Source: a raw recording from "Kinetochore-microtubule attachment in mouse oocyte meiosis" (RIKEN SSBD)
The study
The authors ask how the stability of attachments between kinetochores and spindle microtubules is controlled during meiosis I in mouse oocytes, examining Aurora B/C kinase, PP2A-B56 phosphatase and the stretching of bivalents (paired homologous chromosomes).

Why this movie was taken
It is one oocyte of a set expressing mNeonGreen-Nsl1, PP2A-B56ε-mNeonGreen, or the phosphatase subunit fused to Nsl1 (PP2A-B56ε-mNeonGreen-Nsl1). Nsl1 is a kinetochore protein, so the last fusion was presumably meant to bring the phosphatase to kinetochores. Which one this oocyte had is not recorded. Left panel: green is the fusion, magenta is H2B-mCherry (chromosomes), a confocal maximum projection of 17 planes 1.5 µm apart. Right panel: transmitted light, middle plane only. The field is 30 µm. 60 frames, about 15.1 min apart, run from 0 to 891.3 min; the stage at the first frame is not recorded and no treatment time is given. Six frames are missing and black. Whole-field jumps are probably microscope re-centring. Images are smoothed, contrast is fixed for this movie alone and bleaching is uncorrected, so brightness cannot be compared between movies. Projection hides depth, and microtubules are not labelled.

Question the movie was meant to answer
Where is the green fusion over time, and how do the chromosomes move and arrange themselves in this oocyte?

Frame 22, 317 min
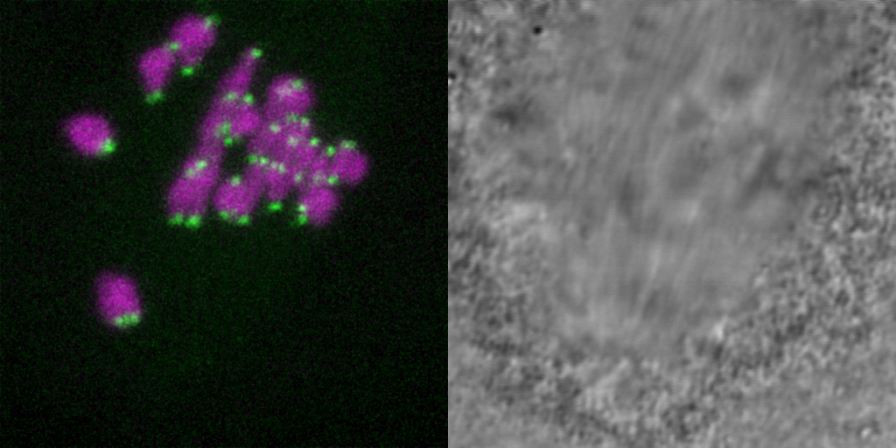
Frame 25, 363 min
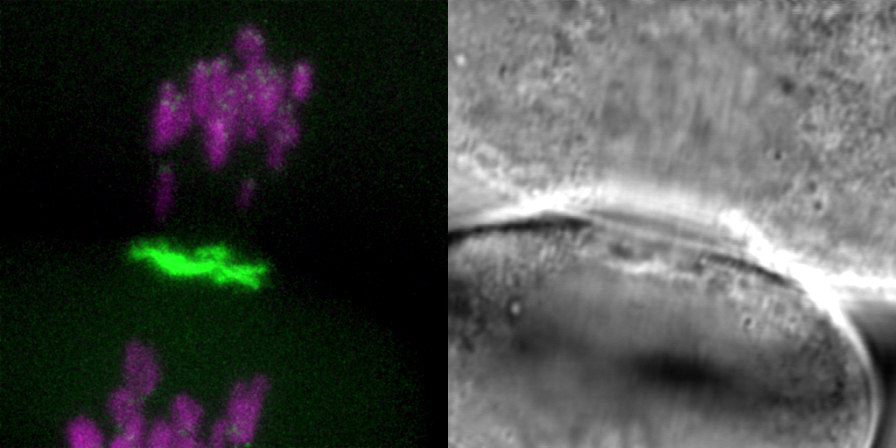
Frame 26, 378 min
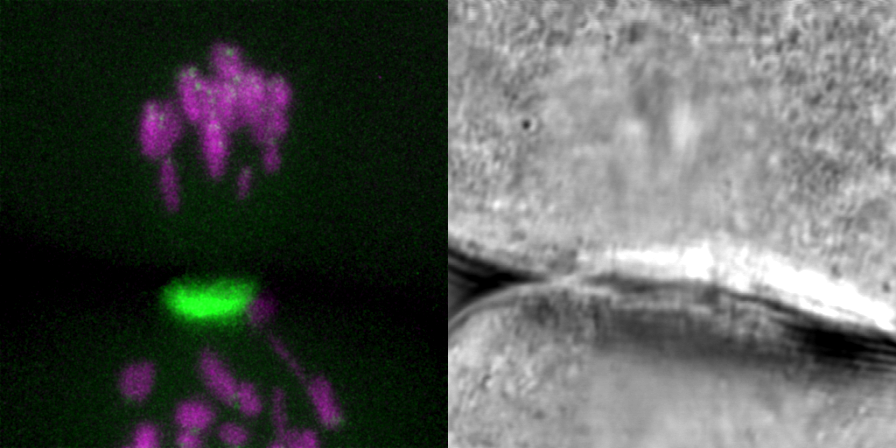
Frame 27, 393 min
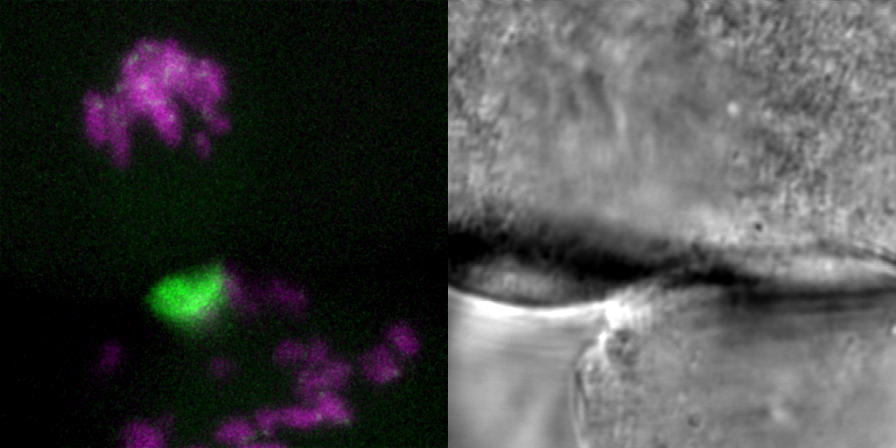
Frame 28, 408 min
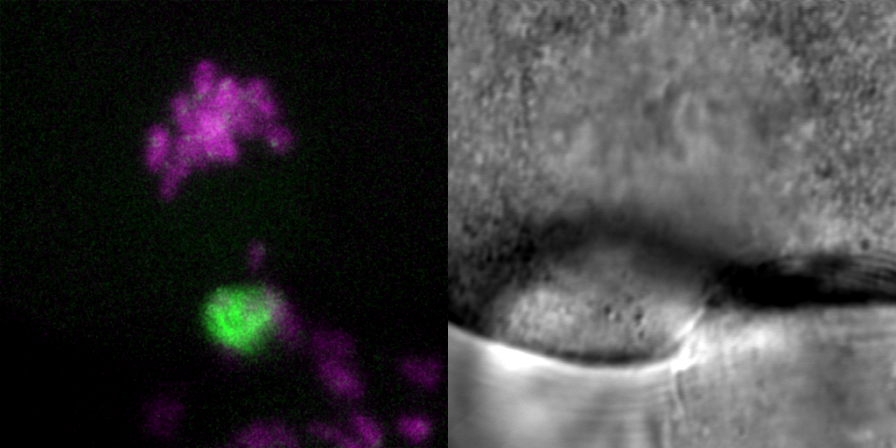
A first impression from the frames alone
The fusion moves from kinetochores to the spindle midzone within about 30 min. In the frames, kinetochore foci are sharp at 332 min. At 363 min an intense 9 µm midzone band is present and foci are at about a third of their earlier contrast. An Nsl1 fusion would be expected to stay at kinetochores, so the band suggests the phosphatase part controls localisation, as for PP2A-B56 with KIF4A in mitosis (PMC7108865). If this is the tethered fusion, the tether does not hold at anaphase, which matters when interpreting the experiment. Whether kinetochore molecules move to the midzone, or a cytoplasmic pool is recruited while kinetochores lose theirs, is not resolved.

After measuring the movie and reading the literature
Kinetochore phosphatase fusion also gathers at anaphase midzone
When chromosomes separate in mouse eggs, a green protein first seen on kinetochores builds up in the middle of the division spindle in two of four recorded eggs, probably the two carrying a phosphatase fusion, but where that protein comes from is not settled.

As this mouse oocyte separates its homologous chromosomes, a green fusion that had marked kinetochores and weakly the chromosomes appears between the two sets. Puncta and short filaments are visible at 347 min, a saturated 9.3 µm band at 363 min, then a compact midbody at the polar-body border that fades. Kinetochore contrast falls to about a quarter over the same interval. The observation is confirmed, and it occurs in two of four movies.

The tests that would decide the interpretation are missing. The construct is not labelled, the midzone is not marked, no molecules were photoconverted and no receptor was disturbed. The one test of source I could run failed to decide: depending on mask and background, the kinetochore foci hold from about a quarter of the band's signal to rather more than all of it, and all chromosome-associated green exceeds the band. So 'moves from kinetochores' is neither shown nor excluded. Kinetochore dimming is not evidence for it, because foci fall equally in L1 (0.24 to 0.06) and L9 (0.34 to 0.10), where no band was seen. Nor does the tether simply fail: foci return in meiosis II.

L20 repeats the midzone body. L1 lacks it over five frames (1.2-1.8 times the cytoplasm's upper range, against 13 and 11 in main). L1 is an imperfect control: a furrow forms, but its chromosome sets later come together. L9 cannot be scored because the midzone leaves the field. Two further features divide the movies the same way, late chromatin signal and time to anaphase read by eye. With file names listing only Nsl1 and B56e-Nsl1, I infer at about 75% that main and L20 carry the phosphatase. That is two oocytes against one scoreable control.

Could processing have made it? A maximum projection can place material from different depths together, but cannot by itself make a saturated band that evolves over seven visible frames and recurs in L20. Contrast clipping does distort amounts, as does projection, which is why the mass balance is weak. Fifteen-minute sampling hides the order of events.

The likely cause, untested here, is binding of B56 to central-spindle partners. The nearest paper opened, PMC7787666, shows B56 on the central spindle in worm oocyte anaphase I; PMC12357305 proposes a BubR1-to-KIF4A switch in mitosis. What may be new is the mouse oocyte and accumulation despite a kinetochore fusion. The source paper could not be opened, and Figure S5E may already show it. The value is mainly a caution about tethered PP2A-B56 after anaphase onset.

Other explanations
1) Transfer from kinetochores (or chromosomes) as the main source. For: opposite changes within 30 min; with broad masks the focal pool is large enough, and the whole chromosome-associated pool is larger than the band. Against: foci fall as much in L1 and L9 with no band seen; with narrow masks the foci are 2-4x too small; non-focal chromatin green falls only 0.102 to 0.069 in main. About 25%, compatible with the best explanation.
2) Untethered PP2A-B56ε-mNeonGreen. For: the record lists it. Against: absent from the file names; germinal-vesicle foci. About 15%.
3) mNeonGreen-Nsl1 itself makes the band. Against: none in L1. It would hold if the labels are opposite to my inference, or if L1's absence reflects its abnormal division. About 10%.
4) Overexpressed protein aggregating or trapped in the dense midbody. For: saturated, long-lasting, expression uncalibrated. Against: orderly puncta, then band, then midbody; L1, with cytoplasmic green visible, has no band. About 12%.
5) L1 lacks the band because its midzone is defective, not because of its construct. For: its two chromosome sets later come together in one cell. Against: the sets first separate 14-27 µm and a furrow is visible at frames 35-36. About 20%.
6) Display, bleed-through or projection artefact. Under 3%.
7) L1's late ring (frame 46 on) as the same structure: it arises about 13 frames after anaphase around a chromosome piece; unidentified.

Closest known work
Nearest: PMC7787666 (passages read). C. elegans oocyte meiosis I: B56/PPTR-1 exclusively, and B56/PPTR-2 partly, on the central spindle in anaphase, through the BUB-1 LxxIxE motif. Same: B56 on the central spindle in oocyte anaphase I. Left as new: mouse, B56ε, and accumulation despite a fusion to Nsl1 (construct inferred).
PMC7108865 (passages read): KIF4A-PP2A-B56 at the mitotic central spindle, citing Bastos 2014 (not opened).
PMC12357305 (passages read): review proposing that PP2A-B56 is redirected from BubR1 to KIF4A in anaphase.
PMC5268449 (passages read): Kif4 in mouse oocyte meiosis; a candidate receptor, no B56 passage returned.
PMC6398977 (passages read): B56α/ε bind Sgo2; bears on the later chromatin signal.
PMC7072534 (passages read): review of PP2A-B56 in mouse oocytes; no midzone passage returned.
PMC5432312 (passages read): B55α diffuse in mouse oocytes.

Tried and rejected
My earlier statement that the band needs at least twice the kinetochore pool was withdrawn: it held for one mask but not across masks and backgrounds, and reverses in L20 with the broadest. A focus measure that masked bright regions also removed crowded kinetochores, so its ratios were discarded. Cytoplasmic green showed no clear fall at frames 25-26 and the sampled area changes as the field moves, so it cannot identify the source. Large bright areas late in main and L20 are chromatin-bound green, not midzone. L20 foci fall more gradually: 0.29, 0.22, 0.19, 0.11, 0.08, 0.06 over frames 21-26.

